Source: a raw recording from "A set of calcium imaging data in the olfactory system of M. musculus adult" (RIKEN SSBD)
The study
In vivo two-photon GCaMP imaging (variant not recorded) of living adult mice, at several stages from sensory neurons in the nose to mitral/tufted cells in the olfactory bulb. The collection was made to compare activity under different nasal airflows and during odors at several dilutions.

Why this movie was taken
It is one trial of an odor dilution series, valeraldehyde 1:100000 with continuous nasal airflow; the record also lists a periodic airflow trial (one artificial sniff per 0.6 s). Odor, dilution and airflow are inferred from file labels; the odor itself may be pulsed. The signal is from mitral/tufted cells, inferred to be dendrites in glomeruli. Both panels show the same 509 x 24 µm strip (about 0.66 µm per displayed pixel). Top: gray fluorescence, lightly smoothed. Bottom: blurred dF/F against the mean of 41-46 s; black no change, red +30%, yellow +80%, white +150% or more, blue -25%, cyan -50%. There are 188 frames, 0.106 s apart, each the mean of 3 scans, covering 41.0-60.8 s of a 315 s recording. The first of six odor presentations is estimated at about 48 s, from other trials too; stimulus times were not recorded. There is no motion or bleaching correction, and detector offset is not subtracted.

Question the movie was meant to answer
Does fluorescence in this strip change around the estimated odor time under continuous airflow, and if so where, when and in which direction?

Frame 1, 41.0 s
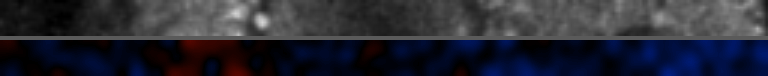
Mitral and tufted cells, the output neurons of the olfactory bulb, are at rest here or only fluctuating spontaneously, about 7 s before the estimated first odor. Each typically sends an apical dendrite into one glomerulus, where axons of sensory neurons sharing one odorant receptor release glutamate onto its tuft. Periglomerular and short-axon cells add inhibition, so an odor can raise calcium in some glomeruli and lower it in others. GCaMP reports that calcium, which enters with spikes and synaptic input, and it lags and smooths the activity.

The mottled fluorescence, brighter in some stretches and dim in others, fits dendritic neuropil of several glomeruli, though their borders cannot be drawn with confidence. The compact bright spots may be thick dendrites or small cell bodies. Beside them, a patch roughly 50 µm wide, about the size of a glomerulus, sits modestly above its own baseline mean, while tissue toward the far end sits slightly below; either could be ongoing activity, noise or slight movement.

The trial asks whether dilute valeraldehyde shifts this resting calcium when steady airflow removes the sniff rhythm, which normally delivers odor in pulses and, in other work, also drives sensory neurons mechanically.

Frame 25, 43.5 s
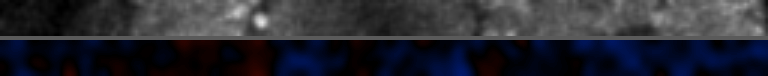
The mitral and tufted cell dendrites show no sustained calcium change, as expected several seconds before the estimated odor. Calcium in the patch beside the bright spots falls about 5% below its own mean by 41.8 s and is weakly above it by 42.3 s. The far end swings further, from about 8-10% low at 41.0 s to about 10% high at 41.6 s and back to 7-8% low by 42.4 s. These are passing fluctuations, not lasting states of those glomeruli. Each spans a whole patch for several frames, which photon noise alone would not produce, so spontaneous firing shared by dendrites of one glomerulus is likely; a brief focus change cannot be excluded.

The most distinct local rise, about 35 µm wide and well under +30%, appears at 42.6-42.7 s beside the dark notch (perhaps a vessel or unlabelled cell) and is gone by 42.8 s. The tissue there shifts sideways by less than 1 µm, too little to brighten it this much, so a brief spontaneous burst in one group of dendrites is the better reading.

Any odor response must exceed this flicker or outlast it.

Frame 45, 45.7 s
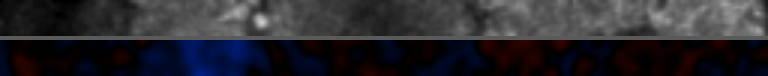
The mitral and tufted cell dendrites remain at rest, with calcium fluctuating in separate local groups and no lasting rise or fall across the strip. Around the notch, the far-end tissue is slightly above its mean at 43.9 s while the tissue on the near side is about 10% below; by 44.3 s they have swapped, and by 44.6 s the contrast has largely faded. The patch beside the bright spots is weakly high at 43.9 s, partly high again at 45.3 s, then dips as a block about 50 µm wide at 45.7 s, by about 10%.

Dendrites sharing a glomerulus often fluctuate together in other work, through common input and electrical coupling, so these wide, coherent patches may be spontaneous glomerular bursts and lulls. The swap beside the notch need not be one event: over the baseline, the two sides fluctuate almost independently, as separate glomeruli would, and tissue there moves by less than 1 µm. A local focus change remains possible. Whether the 45.7 s dip is inhibition or just a lull depends on whether it persists.

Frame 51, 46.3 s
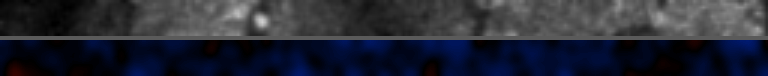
The mitral and tufted cell dendrites are still in spontaneous fluctuation, with no lasting response before the estimated odor. The dip beside the bright spots weakens within about 0.1 s and has broken up by 46.0 s, so it was a passing lull, not sustained inhibition.

Far-end tissue beyond the notch instead rises over roughly 80 µm from 45.8 to 46.1 s, by about 5-10%, then fades at 46.2 s. Its persistence over four frames argues against photon noise and would fit a brief burst shared by dendrites of one or two neighbouring glomeruli. Tissue just across the notch follows a different course, rising, falling and rising again, so two groups of dendrites may be active on separate schedules.

By 46.3 s nearly the whole strip sits slightly below its mean, by about 3-6%. The separate patches have so far fluctuated largely out of step, so a small focus shift or an illumination change is likelier than a simultaneous bulb-wide inhibition, though a chance coincidence of small lulls is also possible.

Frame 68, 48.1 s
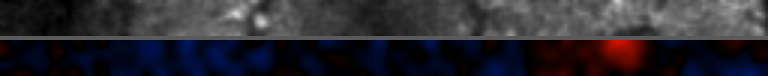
Mitral and tufted cell dendrites show no odor response I can be confident of yet, although tissue on the near side of the notch reaches its strongest rise so far at 48.1 s, close to the estimated odor time. It peaks at roughly +25-30% over about 25 µm, with a weaker rise spreading some 50 µm further along the strip.

A glomerulus beginning to respond could look like this, but the same spot is about 9% below its mean at 46.9 s, above it at 47.5 s and below again at 47.8 s, so its spontaneous activity is already swinging strongly. The rise brightens the local structures in place while the tissue shifts by no more than a few tenths of a micrometre, so calcium in a small, spontaneously active group of dendrites explains it better than sideways movement; a local focus change cannot be ruled out.

The patch beside the bright spots rises weakly at 46.9 s, has mostly faded by 47.1 s and slips about 6% below its mean by 48.0 s, all within resting flicker. Only a rise that persists would favour odor-driven calcium entry.

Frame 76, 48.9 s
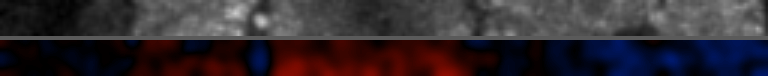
Mitral and tufted cell dendrites may be starting an odor response, about 0.9 s after the estimated onset. At 48.9 s the dim stretch between the bright spots and the next dark gap rises evenly over roughly 130 µm, by about 10%, having been slightly low one frame earlier. This exceeds its earlier fluctuations, and it stops at the two gaps, which favours calcium entry into the dendrites of one large glomerulus or tightly coupled neighbours over a strip-wide focus or illumination change. Tissue on the other side of the bright spots is only weakly raised. A single frame is not enough, so the rise must persist.

Beside the notch, the rise holds near its peak to 48.3 s and is gone by 48.5 s. Three frames of plateau and a quick fall fit a brief calcium transient, not a sustained response. The far end has stayed mostly low since 48.4 s. The round bright spot is low too, but it had begun to dim by about 46 s, before the estimated odor, and keeps its position, so neither odor-driven inhibition nor sideways displacement is supported.

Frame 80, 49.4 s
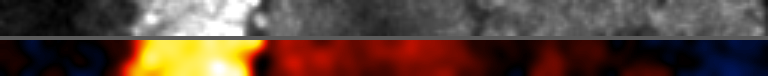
Mitral and tufted cell dendrites now fire a strong calcium response in two compartments, starting about 1 s after the estimated odor onset. The roughly 130 µm stretch beyond the bright spots, already slightly raised at 48.9 s, jumps to about +80% at 49.0 s, then falls to about +20% by 49.4 s. Its neighbour, about 75 µm wide, climbs from near baseline to about +100% in that same frame, passes +150% in places at 49.2 s and is still near +100% at 49.4 s.

Sharp limits at the dark gaps, with the round spot and outer tissue nearly unchanged, argue against movement or illumination. Mouse glomeruli have a median diameter near 78 µm and range up to about 158 µm (PMC12686850), so each compartment could be one glomerulus or, for the wider, two coupled neighbours. Valeraldehyde-driven glutamate release probably recruits both: in the periodic-airflow trial of the same strip, both also jump within about 0.1 s of this recording time, which a spontaneous burst would not be expected to do. Differing receptor input or interneuron inhibition could explain the faster decline in one.

That decline, halving in about 0.15 s, shows this GCaMP can clear quickly. The far-end low is fading, weakening the case for lasting inhibition.

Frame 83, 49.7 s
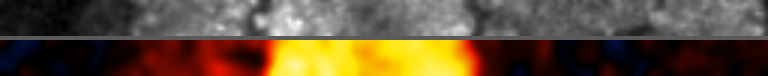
Mitral and tufted cell dendrites in the two responding compartments now fall out of step. Calcium in the narrower one clears steadily from about +100% at 49.4 s to roughly +15% at 49.7 s, halving in about 0.13 s. The roughly 130 µm compartment returns close to baseline at 49.5 s, is only weakly raised at 49.6 s, then jumps to about +80-90% across its whole width at 49.7 s, some 0.6 s after its first burst.

Such an abrupt, shared rise suggests synchronous firing, probably triggered by receptor axon glutamate and amplified by external tufted cells and electrical coupling. Its repeated filling of the same limits suggests one unit or tightly coupled neighbouring glomeruli. The earlier faster decline was therefore the end of one burst, not evidence of weaker drive.

Continuous airflow should lack sniff pulses, and neither compartment showed a regular rhythm before the odor, so residual breathing is not the obvious pacemaker; intrinsic bursting, reverberation through local inhibition or pulsed odor could explain the repeat. Two bursts do not establish a rhythm. The spot in the gap and the far end show no comparable change, arguing against movement.

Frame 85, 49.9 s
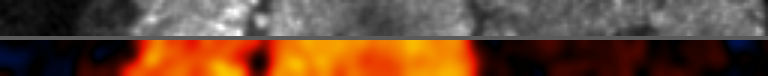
The mitral and tufted cell dendrites of the narrower compartment now join the second burst. Their calcium rises from about +15% at 49.7 s to about +25% at 49.8 s and roughly +45-50% at 49.9 s, across most of their width. Those of the wider compartment hold near +80-90% for one more frame, then start to clear, reaching about +55%.

This order differs from the first burst, when both compartments jumped in the same frame and only a slight rise hinted that the wider one began earlier. The narrower one now follows by one or two frames and rises more gradually, so the delay belongs to this burst and is not a fixed property of the pair. Recovery from its own large first burst, local inhibition or weaker receptor input could slow it; spread between neighbours is also possible.

With a second round about 0.6 s after the first, the interval would suit breathing or pulsed airflow, and the continuous-airflow label is only inferred, but the compartments' resting calcium lacked such a rhythm, so intrinsic bursting or pulsed odor fits at least as well. The spot in the gap and the far tissue stay near baseline, so recruitment remains local.

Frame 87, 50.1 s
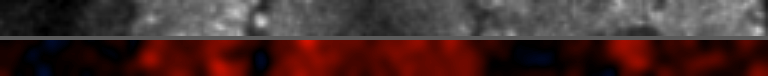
The mitral and tufted cell dendrites in both compartments stop their second burst almost together. Calcium in the wider one falls from about +55% at 49.9 s to about +30% and then near +13% at 50.1 s, while the narrower one falls from about +45-50% to +30% and then about +12%. Halving in a little over 0.1 s suggests firing has largely ceased and calcium is being cleared, with a fairly fast sensor. The spot in the gap stays near baseline, so movement is not the main cause.

The narrower compartment started late but ended with its neighbour, so its second burst was shorter and far weaker than its first, which passed +150%. Receptor adaptation, synaptic depression or periglomerular inhibition could explain this. A common ending would fit a pause in shared input or shared inhibition.

Beside the notch, about 25 µm of tissue rises to about +20-25% for two frames. This is where the 48.1 s rise occurred. The local structures brighten in place with little displacement, so it is probably a separate small transient, of the kind this tissue also shows at rest.

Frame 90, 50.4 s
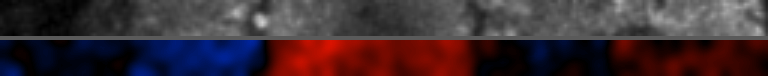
Mitral and tufted cell dendrites in the two responding compartments now diverge. Calcium in the narrower one falls from about +12% at 50.1 s, through a patchy near-baseline state, to roughly 10% below its resting mean at 50.3 s, and it stays there at 50.4 s. The wider one slows its decline near +8% at 50.2 s, then climbs to about +17% without first reaching baseline.

An undershoot requires some resting calcium to lose, so the narrower unit's ongoing activity is probably suppressed, through periglomerular or short-axon cell inhibition, both of which inhibit output neurons in slices (PMC6565375), afterhyperpolarization or reduced receptor input. The single-frame dip at 45.7 s was almost as deep, but this one fills the compartment and already lasts longer. In the periodic-airflow trial the same compartment also drops, further, at this stage of the response. Opposite changes meeting at the gap disfavour an illumination or focus change.

The wider unit's renewed rise comes about 0.6 s after its second burst began, so a third round may be starting, though more gradually. This divergence weakens my suggestion of one shared inhibitory pause. The far end's weak rise remains within flicker.

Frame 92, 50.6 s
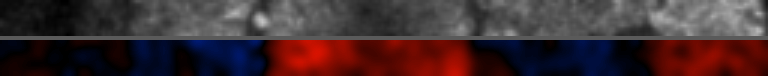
Mitral and tufted cell dendrites in the wider compartment settle into a weak, steady elevation instead of firing a third burst. Their calcium stays near +17% from 50.4 to 50.6 s, well below the +80-90% peaks. Since this sensor cleared by half in about 0.1 s after the second burst, the plateau implies continued calcium entry, probably from low-rate or poorly synchronized firing. The gradual climb I took as a possible third round therefore looks more like a weak tonic phase so far.

The narrower unit's dip becomes shallower and patchier but has not reached baseline, suggesting that whatever suppressed it is easing.

Far-end dendrites over roughly 75 µm rise from about +8% to +18%, then slip to about +13%. This is nearly twice their largest earlier fluctuation and stops sharply at the notch, so they probably fire together as another glomerular unit. Weak, late odor recruitment could explain it, but this tissue also rose spontaneously before the estimated odor, most strongly at 41.6 s, so the cause remains open.

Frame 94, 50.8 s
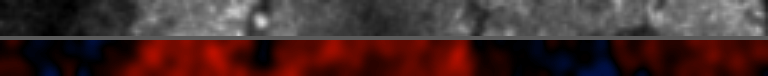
Mitral and tufted cell dendrites in the narrower compartment switch from apparent suppression to renewed calcium entry. Their calcium goes from slightly below the resting mean at 50.6 s, through a patchy near-baseline state at 50.7 s, to roughly +15-20% across most of their width at 50.8 s. Passing baseline supports the earlier suggestion that suppression was easing, but recovery alone would not carry them above it. Rebound firing after inhibition or renewed receptor input could. This is the same compartment that fired the first two bursts, and the spot in the gap and outer tissue rise little, so a focus or illumination change is unlikely.

The wider unit's plateau holds at about +13-18%, slightly weaker at the end. Its neighbour now trails its climb by about 0.4 s, longer than in the second burst, and in the first they jumped together, so any coupling between them is loose.

Far-end dendrites hold near +15% at 50.7 s, then fall to about +8%, so their elevation has lasted about 0.4 s but sustained recruitment there remains unproven.

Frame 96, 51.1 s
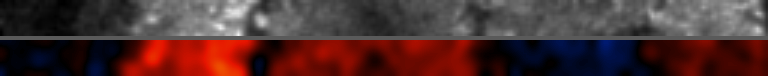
Mitral and tufted cell dendrites in the narrower compartment keep building calcium into a third episode, from about +16% at 50.8 s to roughly +28% at 51.1 s on average. The rise fills most of the compartment and is strongest, above +35%, at bright structures near the gap, probably thick dendrites or small cell bodies with strong calcium entry. Earlier bursts, especially the first, rose much more abruptly, so firing is probably less synchronous now. Renewed receptor input or rebound after suppression remain possible, though continued growth makes a brief rebound alone less convincing.

The wider unit holds its plateau near +12-15%, so the narrower one now exceeds it without a matching burst. Their relation is therefore not a fixed leader-follower sequence.

On the near side of the notch, dendrites sit about 5-9% below their mean over roughly 60 µm. Lateral inhibition recruited by the active glomeruli could do this, but dips of this size occurred there before the odor. The far end stays raised by about 10%.

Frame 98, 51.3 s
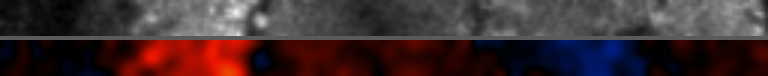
Mitral and tufted cell dendrites in the narrower compartment stop building calcium and ease only slightly, from about +28% at 51.1 s to +24% at 51.3 s. Since this sensor halved in about 0.1 s after the second burst, calcium must still be entering, probably through sustained, poorly synchronized firing.

The wider unit's plateau, in contrast, drains from about +15% to +6%. Firing there is probably weakening, through reduced receptor drive, adaptation or local inhibition, about 0.9 s after this tonic phase began.

On the near side of the notch, dendrites sink further, to roughly 10-12% below their mean at the deepest part. Lateral inhibition from the active units could do this, but the same tissue sank as far, and for longer, between 46.6 and 47.1 s, before the estimated odor, so a spontaneous lull is at least as likely. The far end fades to near +2% as its own episode ends. Dendrites just beyond the wider unit's gap stay at baseline, so the loss is not shared by all tissue out there, which argues against one common focus shift or inhibitory wave.

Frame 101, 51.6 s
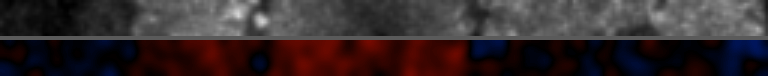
Mitral and tufted cell dendrites in the narrower compartment end their third episode while those in the wider one keep a weak residue. Calcium in the narrower unit eases from about +24% at 51.3 s to +20% at 51.4 s, then drops to about +14% and +6% by 51.6 s. The last step more than halves calcium in 0.1 s, much as after the second burst, so firing probably tapered first and then nearly stopped. Reduced receptor drive, adaptation or local inhibition could each end it.

The wider unit stays near +8-9%, slightly above its +6% at 51.3 s, across most of its width and still above its resting flicker. Its weak tonic phase therefore persists after sagging, without a clear new burst. With the neighbour falling and the spot in the gap unchanged, a focus shift does not explain these two units.

On the near side of the notch, the dip shrinks and breaks up by 51.5 s. It lasted roughly as long as the narrower unit's third episode, which would suit lateral inhibition from that unit, but one coincidence cannot establish a link, and similar lows occur there at rest. The far end is back at its mean.

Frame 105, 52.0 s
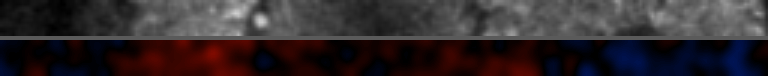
Mitral and tufted cell dendrites in the two responding compartments are now both only weakly active. The wider unit holds near +8% at 51.7 s, then loses calcium and becomes patchy, near +3%, by 52.0 s, as its long weak phase runs down. Firing there is probably subsiding as receptor drive fades, adaptation builds or local inhibition acts.

The narrower unit continues down to about +3% at 51.7-51.9 s, without the undershoot that followed its second burst, then regains about +9% at 52.0 s. This could be renewed firing, but the rise comes in one frame, is not far outside resting flicker and spills a little past the compartment's outer edge, so it must persist.

Just beyond the wider unit's far gap, about 40 µm of dendrites hold near +5-6% from 51.7 s, while tissue around the notch stays about 6% low. That low persists while the narrower unit is quiet, weakening the inhibitory link I proposed; at this size it is indistinguishable from that tissue's resting lulls.

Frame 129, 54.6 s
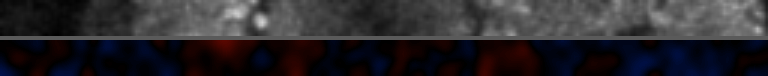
The mitral and tufted cell dendrites return close to rest, and neither responding compartment shows another burst like those at 49.0-49.9 s. The narrower unit's renewed rise fades to near baseline by 52.3 s. It regains about +5-7% at 52.9-53.1 s and, for one frame at 54.5 s, about +9% across its whole width, so it now gives only small, brief events, hardly larger than its resting flicker. Receptor drive has probably dropped, through odor removal or adaptation, though local inhibition could also keep firing low.

The wider unit may keep a weak residue of activity: at 53.3 and 54.1 s it is about +5% across most of its width, ending at its usual gaps, but it is patchy and near baseline by 54.6 s. Sporadic shared firing could do this, yet the size is close to resting flicker.

Tissue around the notch dips about 11% at 52.9 and 54.2 s but rises about 13% at 53.8 s. It swings like this without strong activity nearby, as it did before the odor, which further weakens the lateral inhibition I proposed and fits spontaneous firing in a small group of dendrites.

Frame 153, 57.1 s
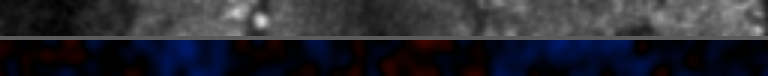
Mitral and tufted cell dendrites in both responding compartments stay near rest, with no burst in either. The narrower unit is slightly raised at 54.8-54.9 s and for one frame at 55.6 s, then mostly just below its mean, reaching about -9% for a single frame at 57.0 s. The wider one is patchy around baseline and never departs from it by more than a few percent, so the weak residue I proposed was not sustained.

Dendrites between the wider unit's far gap and the notch are mostly below their mean from 55.0 s, reaching about -12 to -14% near the notch at 55.8-56.3 s. The far end follows its own course: it is lowest, about -10%, at 55.1-55.2 s and rises to about +9% at 56.1 s while the near side stays low. Independent spontaneous lulls and bursts in separate glomeruli fit this, and reduced firing through local inhibition or weaker receptor input could deepen the near-side low; a slow focus drift cannot be excluded there. Bleaching alone would not spare the wider unit and reverse at the far end.

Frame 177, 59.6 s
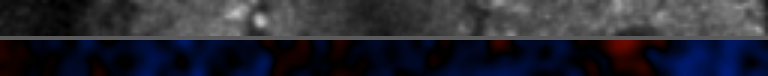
The mitral and tufted cell dendrites remain near rest, with one weak episode in the wider responding compartment. At 58.4 s their calcium is about +5% on average, up to about +10% toward the far gap, where the rise stops. It stays slightly raised to 58.7 s, but by 58.5 s weak rises also appear in the tissue beyond both gaps, and by 58.9 s the compartment is at or slightly below baseline. Brief, sparse firing shared within the glomerular unit could start this, though the later spread also allows a small focus or illumination change, and nothing ties it to lingering odor.

The narrower unit stays patchy, at or up to about 7% below its mean, so the strong bursting of 49-50 s does not return.

Tissue above the notch is about 12-14% low at 57.4-57.7 s, stays mildly low through 59.4 s, then turns weakly positive from 59.5 s, as the far end goes from about +7% at 58.7 s to -8% at 59.6 s. These opposite swings come without a matching sideways shift of the tissue, so separate spontaneous activity on the two sides is the simpler reading; they need not be excitation paired with inhibition.

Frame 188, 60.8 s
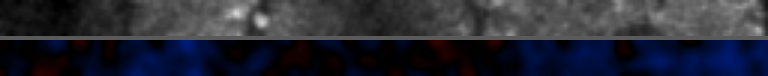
The mitral and tufted cell dendrites end the movie near rest, with only brief, weak fluctuations. Calcium in the narrower responding unit rises about 4% on average at 60.0-60.1 s, up to about 8% near the bright spots, and is below its mean by 60.3 s, well within resting flicker. The wider unit remains patchy around baseline. The far end goes from about -10% to +5% by 60.3 s and is low again by 60.5 s, while tissue above the notch swings on a different schedule, as separate spontaneously active glomeruli would.

Across the trial, calcium rises strongly in only two units, from about 1 s after the estimated odor, in two bursts followed by about 2 s of weaker, uneven activity; the far end rises more weakly around 50.5-51.1 s. Odor-driven input is probable, since the periodic-airflow trial of the same strip shows the two units bursting at nearly the same recording times, though stimulus times are unrecorded. The narrower unit's undershoot at 50.3-50.5 s exceeds its resting lows and also appears in that trial, so a real drop in activity is likely; its mechanism is not reported, and no long-lasting decrease is established.

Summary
Mitral and tufted cells collect receptor axon input through dendritic tufts in glomeruli, while local interneurons shape their firing; GCaMP reports the resulting calcium. From 41.0 to 48.8 s, these dendrites show only brief, local fluctuations, coherent within sharply bordered patches that probably are glomerular units. At 48.9 s calcium rises weakly in a roughly 130 µm compartment beyond the bright spots. At 49.0-49.2 s this wider unit reaches about +80% and its 75 µm neighbour passes +150% in places. Both fall, then burst again at 49.7-49.9 s, the wider unit leading. By 50.1 s both are near +12%, so firing has probably almost stopped. The units then diverge: at 50.3-50.5 s the narrower one is about 10% below its mean while the wider one is raised, and each has weaker, less synchronous activity until about 52 s. Afterwards they stay near rest. Far-end dendrites rise to about +18% at 50.5 s. Tissue beside the notch fluctuates before and after, more than its sub-micrometre shifts can explain, so probably through spontaneous firing.

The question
Partly answered. Fluorescence clearly changes: dendrites in two adjacent compartments, either side of the bright spots, rise from 48.9 s, about 0.9 s after the estimated odor. They burst at 49.0-49.4 and 49.7-49.9 s, then stay unevenly raised until about 52 s. The main direction is up; the only compartment-wide decrease linked to the response is the narrower unit's brief dip of about 10% at 50.3-50.5 s. Size, sharp borders and quiet surrounding tissue make movement an unlikely cause of the bursts. In the periodic-airflow trial of the same strip, the same units start within about 0.1 s of this recording time, so odor is the likely cause, though stimulus times are unrecorded. In that trial both units also follow the 0.6 s airflow cycle before and after the response; here they do not, which supports the continuous-airflow label. One trial of each cannot establish how airflow changes the response.

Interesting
1. Bursts start about 0.6 s apart although neither unit has a regular rhythm at rest. That makes residual breathing or mislabelled airflow less likely; pulsed odor or circuit bursting could pace them. I am sure of two bursts, not of a rhythm. Record breathing, nasal pressure and odor across all six presentations.

2. Both units jump in the same frame in the first burst, but the narrower one lags by one or two frames in the second, and barely joins it under periodic airflow. Slower recovery, local inhibition or different receptor input could explain this. I am confident in the second lag, less so in its cause. Faster scans with receptor axon glutamate imaging would compare input timing; silencing one glomerulus would test spread.

3. The narrower unit dips below its mean at 50.3-50.5 s while its neighbour is raised, then regains calcium by 50.8 s. The dip outlasts resting lows and, like the later rise, appears under periodic airflow too, so I am fairly confident it is real. Inhibition followed by rebound or renewed input is plausible but untested. Local GABA receptor block or voltage imaging could separate inhibition from afterhyperpolarization or reduced receptor input.

